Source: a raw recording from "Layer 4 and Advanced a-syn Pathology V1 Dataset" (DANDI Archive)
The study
Alpha-synuclein preformed fibrils (PFFs), which seed Lewy-like aggregates, were injected into mouse primary visual cortex (V1), and neuronal calcium was later imaged in vivo: in layer 4 (Scnn1a-Cre:GCaMP8s mice, 3-6 months after injection) and at an advanced stage (Thy1-jRGECO1a mice, 11-13 months).

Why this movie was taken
It is one of many runs, with spontaneous activity or visual stimulation, collected to follow activity in V1. This is a spontaneous run in live Thy1-jRGECO1a mouse 1181, 13 months after injection; whether it received fibrils or was a control is not stated. Two-photon imaging of jRGECO1a, a red calcium indicator in excitatory neurons that brightens when they fire; it does not label aggregates. Left: fluorescence, fixed contrast. Right: same field, dF/F against each pixel's 30th percentile, black 0% to white +51%; fine speckle is noise, embossed edges are tissue motion. Raw frames 1199-1798 of 3005 at 10 Hz, 4 averaged per frame (0.4 s); 150 frames, 0-59.6 s of the clip. Frames were rigidly aligned (largest shift 10 px) and smoothed in time and space, so brief events are blurred. Scale and depth not given; the view may be rotated or mirrored. Not chosen for content; may be uneventful.

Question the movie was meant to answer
Without a visual stimulus, which cells, if any, change in calcium signal, when, and are changes isolated or shared across the field?

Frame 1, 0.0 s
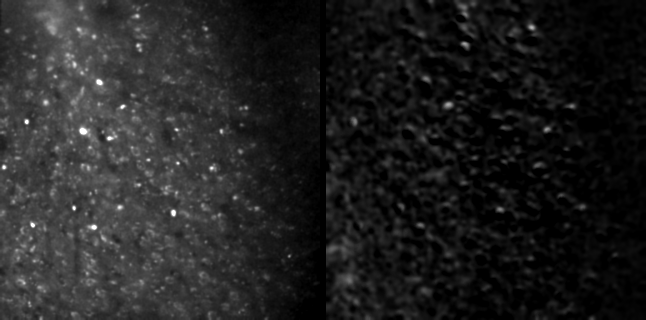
Excitatory neurons of an aged mouse's primary visual cortex fill this field, expressing jRGECO1a from the Thy1 promoter. When such a neuron fires, voltage-gated channels admit calcium, the indicator brightens within tens of milliseconds, and the signal decays over hundreds of milliseconds as pumps and buffers clear it. Without a visual stimulus, recurrent cortical input, thalamic drive and arousal still make V1 neurons fire, either sparsely or in shared bouts. The run probes that internally generated activity; in other work, alpha-synuclein aggregates disturb synapses and excitability, but this animal's treatment is unstated and no aggregates are labelled.

At this moment the network looks quiet. Many small cell bodies sit in diffuse neuropil glow, with unlabelled dark gaps that are probably vessels. A few compact bodies are very bright in fluorescence yet mostly lack a matching dF/F rise, so their brightness is probably steady: high expression, chronically raised calcium, or indicator or lipofuscin built up in lysosomes, as known in aged and jRGECO1a-expressing neurons. The dF/F map holds only scattered weak spots, many paired with dark crescents, which points to slight tissue displacement rather than firing. A faint diffuse elevation near one edge could be neuropil activity, but one frame cannot establish that.

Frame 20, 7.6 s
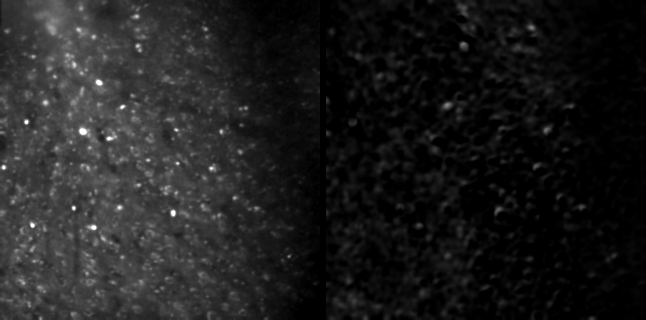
The network stays quiet over these 7.6 s: no cell body shows a clear rise and decay, and no wave of activity crosses the field. The only candidate signal is weak and diffuse. The elevation near the field's edge falls by about half within 0.8 s, flickers back at 1.6-2.0 s, and lifts again to about 5% at 4.4-4.8 s while the whole field gains one or two percent. Small, brief gains of this kind would suit local dendrites and axons taking up calcium together, but they are close to the noise.

A few compact spots stay weakly raised at the same places throughout. Firing in discrete bursts should make them flare and fade, so they probably reflect a small offset from baseline, through slight focus change or sustained calcium. At 4.8-5.2 s aligned streaks cross most of the field and are gone by 6.4 s, which indicates the brain moving, not cells firing together. The weak diffuse lift precedes the streaks slightly, so the two may belong to one small movement. The brightest bodies hold steady, supporting the earlier view that their brightness is not ongoing activity.

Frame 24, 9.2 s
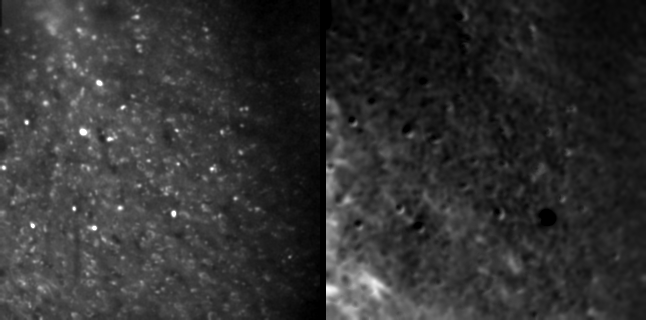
The quiet network now appears to enter a shared calcium rise, the first strong one of this clip. At 8.8 s, diffuse signal lifts along one margin and its adjoining corner. By 9.2 s that corner is strongest and a weaker elevation covers much of the field. This blanket without flaring cell bodies suggests neuropil: dendrites and axons of many neurons taking up calcium together, with any cell-body firing too weak or blurred to separate. The gradient could mean recruitment spreading from the margin, or simply stronger local drive.

Tissue displacement comes first, with streaks sharpening at 8.0-8.4 s and paired crescents persisting around the bright bodies. The animal probably moved, and in other work movement and arousal activate V1. An axial shift could also mimic part of the rise, although the compact bodies stay almost as sharp as before. The brightest bodies look dark in dF/F because the light they gain is small against their high baseline, as expected of indicator that no longer responds. A round patch also stays dark, perhaps a vessel or unresponsive structure.

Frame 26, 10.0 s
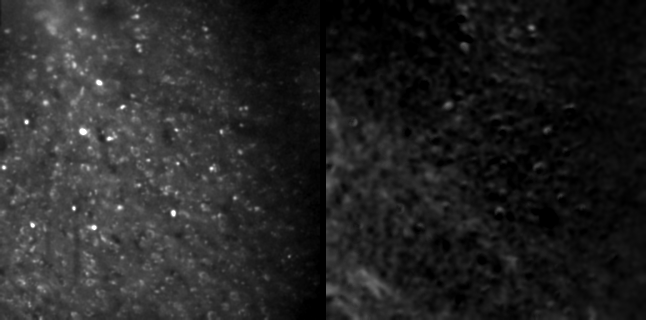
The shared rise subsides almost as soon as it peaks. The diffuse elevation weakens everywhere by 9.6 s, and by 10.0 s roughly a third of it remains, a glow along the margin side and a weak oblique streak in the corner that was strongest. The signal shrinks in place rather than travelling, so no wave crosses the tissue. A fall this fast suits calcium being pumped out of neuropil after a brief burst of input: in Thy1-jRGECO1a lines the half-decay in V1 is only 110-180 ms [PMC6181368], shorter than one 0.4 s step here.

The crescents around the brightest bodies fade over the same interval, so some displacement accompanied the event. Loss of focus is nevertheless a weak explanation, because the compact bodies keep their width and total light while the haze between them comes and goes. A network event is therefore likely, though a small axial shift cannot be excluded. The dark round patch now merges with the dimmer surround. A few small spots appear at 10.0 s; many have dark neighbours, so residual displacement is likelier than single-cell firing unless they persist.

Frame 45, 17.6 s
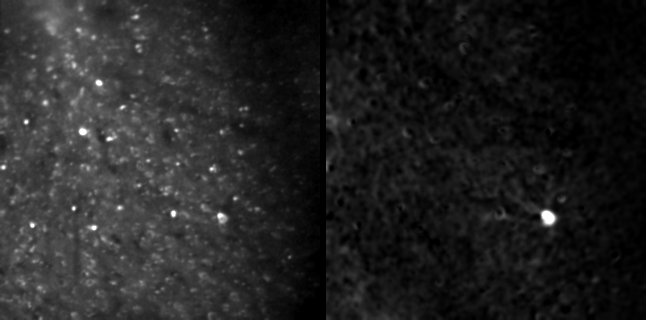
The network produces three more shared rises, and one neuron then breaks into a strong, isolated calcium rise. Diffuse signal returns at 10.4, 12.4 and 14.4 s, each time at the same corner and margin, so with the first event it recurs every one to two seconds. Such a train would suit rhythmic input reaching neuropil together; tissue displacement accompanies it, so movement or arousal could drive both.

The neuron's soma is still dark in dF/F at 14.4 s, starts to brighten as the last rise fades at 14.8 s, and by 16.0-16.4 s has reached about three times its quiet fluorescence. Thin processes converge on it, probably dendrites loaded with calcium by back-propagating spikes. A few nearby bodies also brighten by up to about a third, probably through displacement, but nothing matches the soma. A signal held this long outlasts the indicator's decay, suggesting repeated firing or slow calcium clearance. Its start just after a shared rise might mean common input, though the earlier rises recruited no such cell.

This soma sits where the dark round patch was, so that patch was probably this neuron in a low-calcium state. Its darkness hints that its baseline is set by a more active level.

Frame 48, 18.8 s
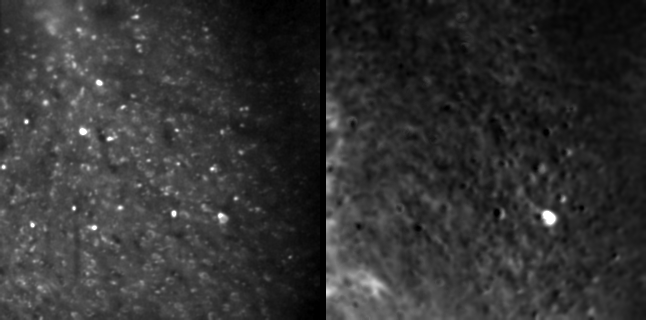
The shared diffuse rise returns for a fifth time, again strongest at the same corner and along its margin, while the single active neuron stays high. The order is also familiar: tissue displacement builds at 18.0-18.4 s, and the diffuse signal then lifts to a peak at 18.8 s, reaching weakly across much of the field. This sequence would suit a movement or arousal bout bringing input to V1, with calcium entering dendrites and axons together; no separate group of cell bodies flares.

Lost focus explains it less well. The compact bodies are most blurred at 18.0 s, before the rise, and look sharper again as the signal peaks. Several steady bright bodies turn dark in dF/F at 18.8 s, but the light added here falls on bright and dim structures alike, so against a high baseline it scarcely registers. Movement shapes the embossed texture, and may still add to the signal.

The active soma keeps most of its intensity through the displacement, so its prolonged rise looks independent of this event. Its processes are harder to separate from the raised surround.

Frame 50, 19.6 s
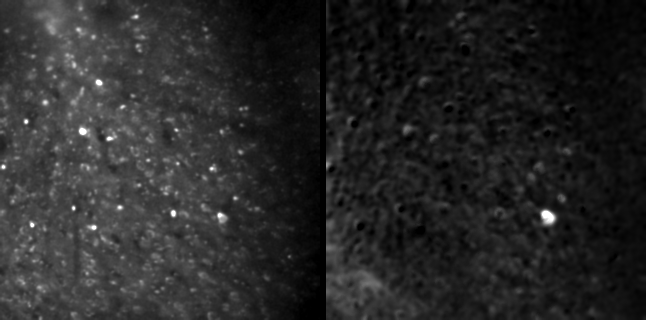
The fifth shared rise falls after a short plateau. Diffuse signal holds through 19.2 s, then drops by about half across the field within one 0.4 s step, leaving a weaker glow that is clearest in the corner that was strongest. It again shrinks in place, as expected if neuropil across the field stops receiving input together and pumps clear the calcium, with the most strongly raised patch staying highest above baseline.

The fall and the tissue motion partly separate. At 19.6 s several steady bright bodies are still dark or edged with crescents, so the tissue has not fully settled although half the diffuse signal is gone. That modestly favours a real neuropil component. Faint new spots beside dark crescents are probably displaced bodies, not firing cells.

The isolated neuron remains strongly raised, but it has slipped about 15% of the way back from its peak toward its quiet level. One side of its soma looks slightly dimmer, so an early calcium decline is likelier than displacement alone.

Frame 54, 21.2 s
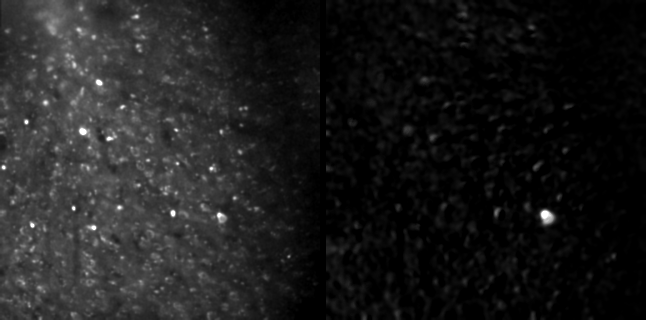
The network returns to its quiet state while the single active neuron stays high. The diffuse signal is mostly gone by 20.0 s, and the corner's remnant fades last, reaching near baseline by 21.2 s, as expected if neuropil calcium is cleared once shared input stops. The dark bodies recover between 19.6 and 20.4 s as the last glow disappears. Their recovery need not mean that focus returned, because a body with a high baseline looks dark in dF/F whenever its surround is raised.

A small patch at the margin outlasts the field, brightens to 20.4 s and is nearly gone by 21.2 s. It might be a brief transient in a cell or process, but tissue shifting at the field's edge could mimic it.

The active soma has now stayed strongly raised for nearly 6 s, through the shared event and its end, and still holds about 80% of its peak rise. This slow loss, far slower than the indicator's own decay, would fit repeated firing that is waning or impaired calcium clearance. Its neighbours remain quiet, so the rise is still isolated.

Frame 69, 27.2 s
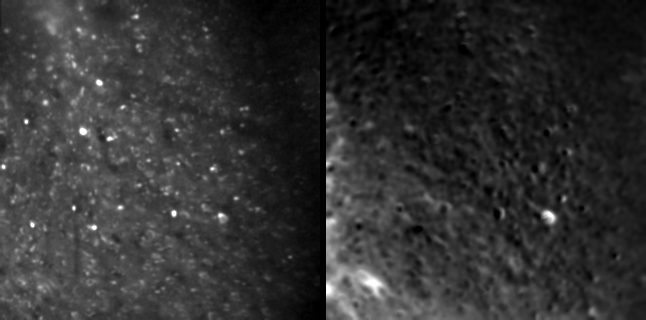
The shared diffuse rise returns a sixth time after about six quiet seconds, broad and strongest at the same corner. The field is still near baseline at 26.4 s, so the rise develops within 0.8 s. Neuropil across V1 is probably loading calcium together, perhaps during an arousal or movement bout. The same oblique patch brightens in that corner over cells that keep their places and outlines, as expected of a bundle of processes sharing the input. Many steady bright bodies turn dark in dF/F without matching bright crescents, but they keep their total light and lose only a few percent of their sharpness. A small axial shift may therefore accompany the event without accounting for most of it.

The isolated neuron has now stayed raised for about 12 s, through the quiet stretch, making one brief burst very unlikely. Its signal weakens from about 23 s in the still tissue, so its calcium is probably declining slowly. It holds level through the shared rise itself, and no other soma clearly joins it.

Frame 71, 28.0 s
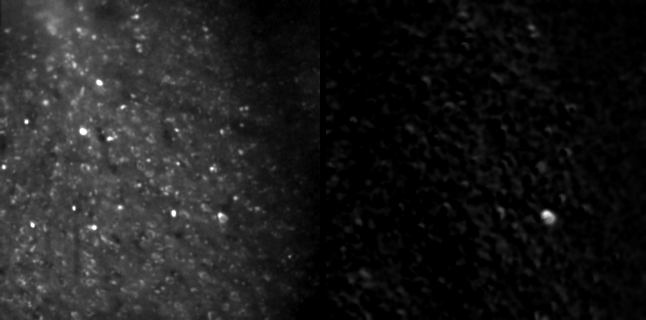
The sixth shared rise collapses as quickly as it came. Diffuse signal falls by roughly half by 27.6 s and by 28.0 s is back at the level it had before the event, with even the bright oblique patch in the corner nearly gone. With a half-decay of 110-180 ms in this kind of mouse [PMC6181368], jRGECO1a would leave little signal 0.4 s after a brief burst of input. The temporal smoothing stretches the event, whose true length may be no more than about 0.4 s. So the missing tail is what clearance from neuropil predicts, not a sign against it. The steady bright bodies recover in dF/F by 28.0 s as the haze around them disappears, and small cells near the corner look slightly crisper, so a minor return of focus may contribute.

The isolated neuron is again the only strongly raised soma. It now holds about 70% of its peak rise, having declined gradually before and after the shared event, which fits waning firing or slow clearance rather than displacement.

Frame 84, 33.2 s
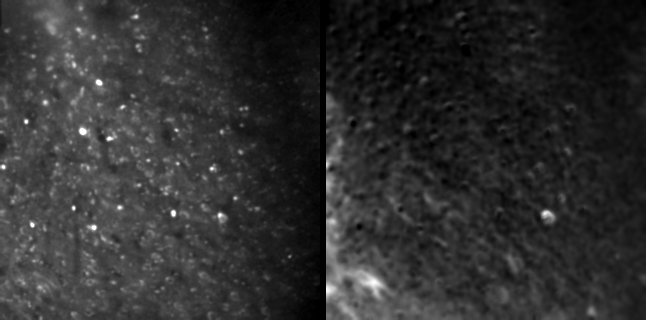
A seventh shared rise ends about five quiet seconds. Diffuse signal is near baseline at 32.4 s but covers much of the field by 33.2 s, strongest along the same margin and corner. Neuropil loaded by a movement or arousal bout could rise this fast. The steady bright bodies become dark pits in dF/F, yet they keep their width and total light, so they are probably unresponsive structures within a brighter surround, not bodies leaving focus. The same oblique corner patch brightens again, which suggests that the same processes share the input each time. Thin oblique streaks also emerge mid-field; they could be calcium-loaded dendrites, or processes shifted into view.

The isolated neuron stays raised through the quiet stretch, now nearly 17 s after it first appeared fully bright. Its soma looks somewhat weaker by 30.4-31.6 s, while the tissue is fairly still, and holds about 60% of its peak rise at 32.4 s, which favours a slow calcium decline. Prolonged firing that is waning, or sluggish clearance, would both fit. No other soma shows a clear, sustained rise.

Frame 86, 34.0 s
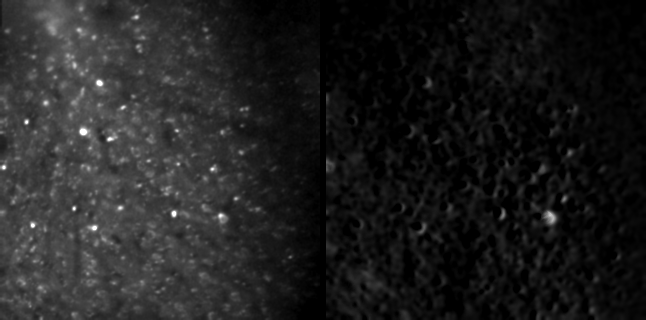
The seventh shared rise ends within 0.8 s, and the tissue is displaced sideways as it goes. At 33.6 s the diffuse signal is weaker while the corner patch persists, dimmer, in the same place; by 34.0 s that patch and the mid-field streaks are mostly gone and the field is close to its level before the event. Clearance of a short neuropil transient would end this way, because the indicator's own decay is shorter than one step here.

The steady bright bodies change from plain dark pits to dark-bright pairs with the bright crescent on the same side of each. The movement thus becomes most obvious as the diffuse signal disappears, so displacement of this kind does not by itself produce the rise.

The isolated neuron remains strongly raised in both views, so its calcium outlasts this event too. Displacement distorts its outline, so further decline cannot be judged here, and no other soma joins it.

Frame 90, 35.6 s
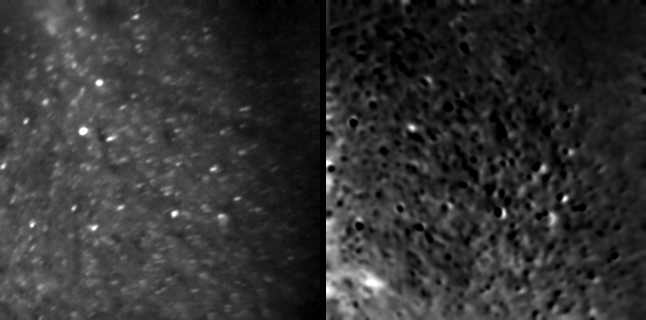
The network enters an eighth shared rise, only about 2 s after the seventh and slightly stronger, with no settled quiet period between. The tissue moves first: at 34.4-34.8 s the compact bodies are strongly smeared while the diffuse signal is still low. Diffuse signal then lifts at 35.2 s and climbs steeply by 35.6 s, strongest along the same margin and at the same oblique corner patch. Neuropil driven by one continuing movement or arousal bout could respond this way, following motion by about a second. Smearing this strong without a rise at 34.4 s argues that lost focus does not create the diffuse signal. It does deepen the dark pits and blur small cells, so fine detail at 35.6 s cannot be trusted.

The isolated neuron stays bright through 35.2 s, then weakens sharply in both views at 35.6 s. A drop this abrupt after about 20 s, coinciding with its neighbours' blurring, more likely reflects lost focus than calcium clearance; its brightness once the tissue settles should tell. New small spots adjoin dark pits, so none is convincing firing.

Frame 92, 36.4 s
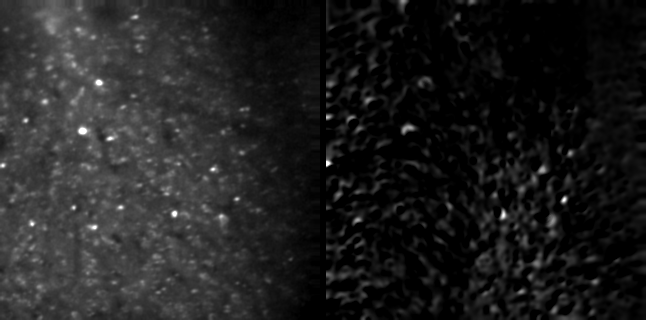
The eighth shared rise collapses within 0.8 s, while the tissue stays displaced. The diffuse signal and the oblique corner patch both weaken in place by 36.0 s. By 36.4 s the patch is gone and the field as a whole is back near its level at 34.4-34.8 s, with no wave crossing it. That is what neuropil with fast clearance should do after a brief burst. The compact bodies remain about as smeared at 36.4 s as at the peak, so the haze vanishes without the tissue returning to focus, which again separates the rise from the movement.

Dark pits give way to aligned crescents across much of the field, which marks a sideways component to the displacement.

The isolated neuron does not regain its earlier intensity, although its soma is still visible. Because its neighbours are still blurred, lost focus remains a sufficient explanation, and real calcium decline cannot be judged until the tissue settles. The remaining bright spots mostly border dark bodies, so none is convincing firing.

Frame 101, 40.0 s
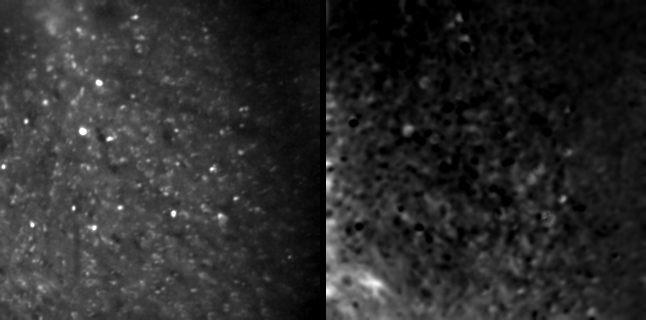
The isolated neuron is still active: its dimming was largely lost focus. The compact bodies are most blurred at 36.8-38.0 s, when its soma is weakest, and as they sharpen at 38.8-39.2 s it climbs back to about twice its quiet level, over half its peak rise. It stands out little in dF/F only because its baseline there is set by its own long active period. Slow calcium decline since its peak remains real.

The strong blur at 36.8-38.0 s brings no shared rise, and the usual corner gains nothing. Losing focus is therefore not enough to produce the diffuse signal, although an axial shift in another direction could differ.

The network is otherwise quiet until a ninth shared rise appears between 39.2 and 40.0 s along the same margin and corner patch, with little sideways slip before it. Neuropil receiving a new burst of input could do this. The steady bright bodies become dark pits and lose about a tenth of their contrast, so some axial movement probably accompanies it. No cell body clearly flares.

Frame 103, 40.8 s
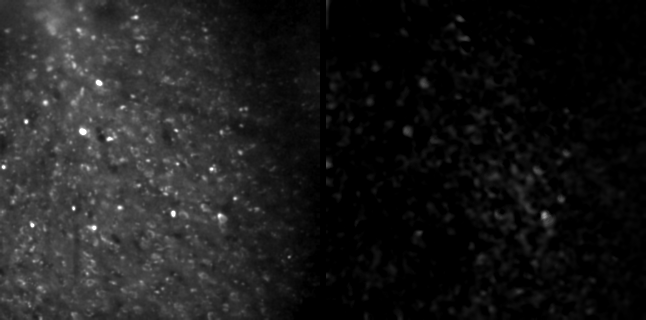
The ninth shared rise ends within 0.8 s, leaving the network quiet again. The diffuse signal and oblique corner patch fall by roughly half by 40.4 s and are essentially gone at 40.8 s, fading in place rather than travelling. Neuropil clearing calcium could do this, because the indicator's half-decay in such mice, 110-180 ms [PMC6181368], leaves no visible tail at this sampling. Small cells also sharpen in raw fluorescence, many as rings, so a modest return of focus accompanies the fall and may contribute to it.

The larger soma with a faint process, in the place of the active neuron, is raised in dF/F and remains at about twice its quiet fluorescence. With the tissue in focus it holds nearly the level it had before the blurred spell, so its elevation probably never ended, and sustained firing or slow clearance both still fit. One steady bright body keeps its modest elevation throughout, which suggests a baseline offset rather than firing.

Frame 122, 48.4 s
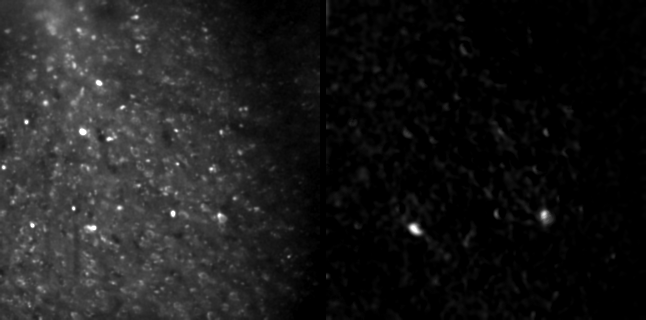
A second neuron has begun firing in separate bursts, while the rest of the network stays quiet. Its calcium is low at 43.2 s, strongly raised at 44.8 s, falling at 46.0 s, close to baseline at 47.2 s as a faint ring, and high again at 48.4 s. That decline takes over a second, slower than the indicator's own decay, so spiking probably tapers off or a large calcium load takes time to clear, unlike the first neuron's sustained elevation. Motion is an unlikely cause, because neighbours show no matching change and raw fluorescence rises too. The rise lies beside one of the steady bright bodies, which does not visibly flare itself: either two touching cells, or one cell with an unresponsive bright inclusion.

The larger soma of the first neuron stays raised throughout at about twice its quiet fluorescence, with only a slight strengthening by 47.2-48.4 s. Its long elevation is thus continuing, and that small change is too slight to show a new burst. The streaks at 42.0-43.2 s again look like displacement, without a strong shared rise. Activity is therefore isolated to these two cells.

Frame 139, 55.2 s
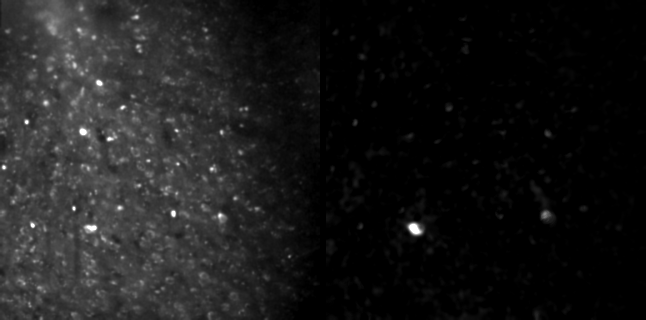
The second neuron has moved from brief bursts to a longer bout of activity, while the first is slowly quieting. The second cell's calcium falls steeply between 48.4 and 49.6 s, is only a faint crescent at 50.8 s, and by 52.0 s is at the display ceiling, where it stays through 55.2 s. A plateau of over 3 s outlasts the indicator's decay, so spikes are probably recurring; slow clearance alone fits poorly, since this cell had just dropped within about a second. The raised raw fluorescence and persistence as tissue settles argue against motion.

The larger soma, probably the first neuron, dims gradually from about 50.8 s. An adjoining process is clearest at 50.8-52.8 s and fades with it, as expected of a calcium-loaded dendrite clearing, although displacement or another out-of-focus cell could contribute.

The two cells follow different time courses, so nothing indicates a common drive. Crescents and streaks subside without a shared rise, again showing that not every displacement produces one.

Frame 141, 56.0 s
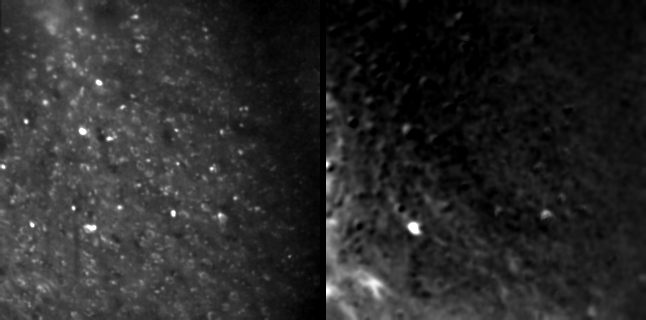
The network enters a tenth shared rise, ending about 15 s without one. Diffuse signal lifts at 55.6 s along the usual margin and corner and strengthens by 56.0 s, while a broad zone farther from them stays near baseline. A movement or arousal bout could load neuropil this way, and at 55.6 s the rise precedes most of the visible displacement. By 56.0 s dark pits lie over the steady bright bodies and the same oblique corner patch returns, but the bodies keep nearly all their sharpness. The same processes are therefore probably taking up calcium again, with movement adding texture on this side.

The second neuron stays at the display ceiling, now about 4 s into its bout, with no sign that the shared event started or stopped it. A thin process near its soma appears at 55.6 s and remains; because it emerges with the shared rise, it may be part of the active neuropil or shifted tissue rather than this cell's dendrite. The first neuron remains raised, its adjoining process lost in the surround. No other soma convincingly fires.

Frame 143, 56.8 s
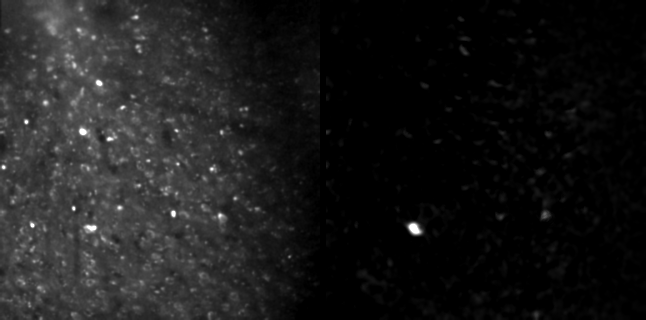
The tenth shared rise collapses within 0.8 s, while the second neuron keeps its calcium high. Diffuse signal and the oblique corner patch both drop by roughly half by 56.4 s. By 56.8 s the tissue nearest the margin is back at its level before the event, with only faint traces in the corner. Such a fall is what brief neuropil input and jRGECO1a's fast decay would give. The compact bodies change little in sharpness across the event, so a return to focus explains only a small part at most.

The second neuron remains at the display ceiling, now nearly 5 s into its bout. Its independence from the field-wide fall supports recurring spikes in this cell, although the ceiling may hide a slow decline. The thin process near it fades with the shared rise, so it probably belonged to that event, not to this cell's loaded dendrite.

The first neuron is only faintly raised in dF/F and declining slowly, though still about twice as bright as in its original quiet state. Scattered new flecks look like displaced cell edges, and no other soma convincingly fires.

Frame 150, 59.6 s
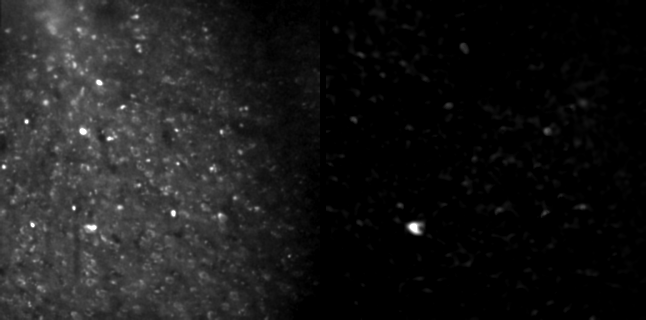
The second neuron holds high calcium to the end of the clip, more than 7 s into its bout, although the bout may be starting to wane. Its soma fills the display ceiling through 58.4 s, then a notch opens on one side at 58.8 s and persists to 59.6 s, while about a quarter of its rise in raw fluorescence is lost. The same cell became a ring or crescent when its earlier bursts cleared, so calcium may be falling unevenly across the soma. But crescents elsewhere change sides around 58.4-58.8 s, so displacement against the adjoining bright body could equally cut the notch.

The first neuron has faded to a faint crescent in dF/F, as expected if its firing is waning and pumps are clearing the calcium. It is not back at rest: about a third of its peak rise remains above its level before 14 s. Fine oblique streaks at 57.2-57.6 s vanish by 58.4 s without a shared rise, probably shifted processes. One small round body brightens weakly from 58.8 s beside a dark partner, too ambiguous to call firing. Across the clip, clear somatic activity therefore belongs to two cells on different schedules, while ten brief shared rises most likely reflect neuropil, with some movement mixed in.

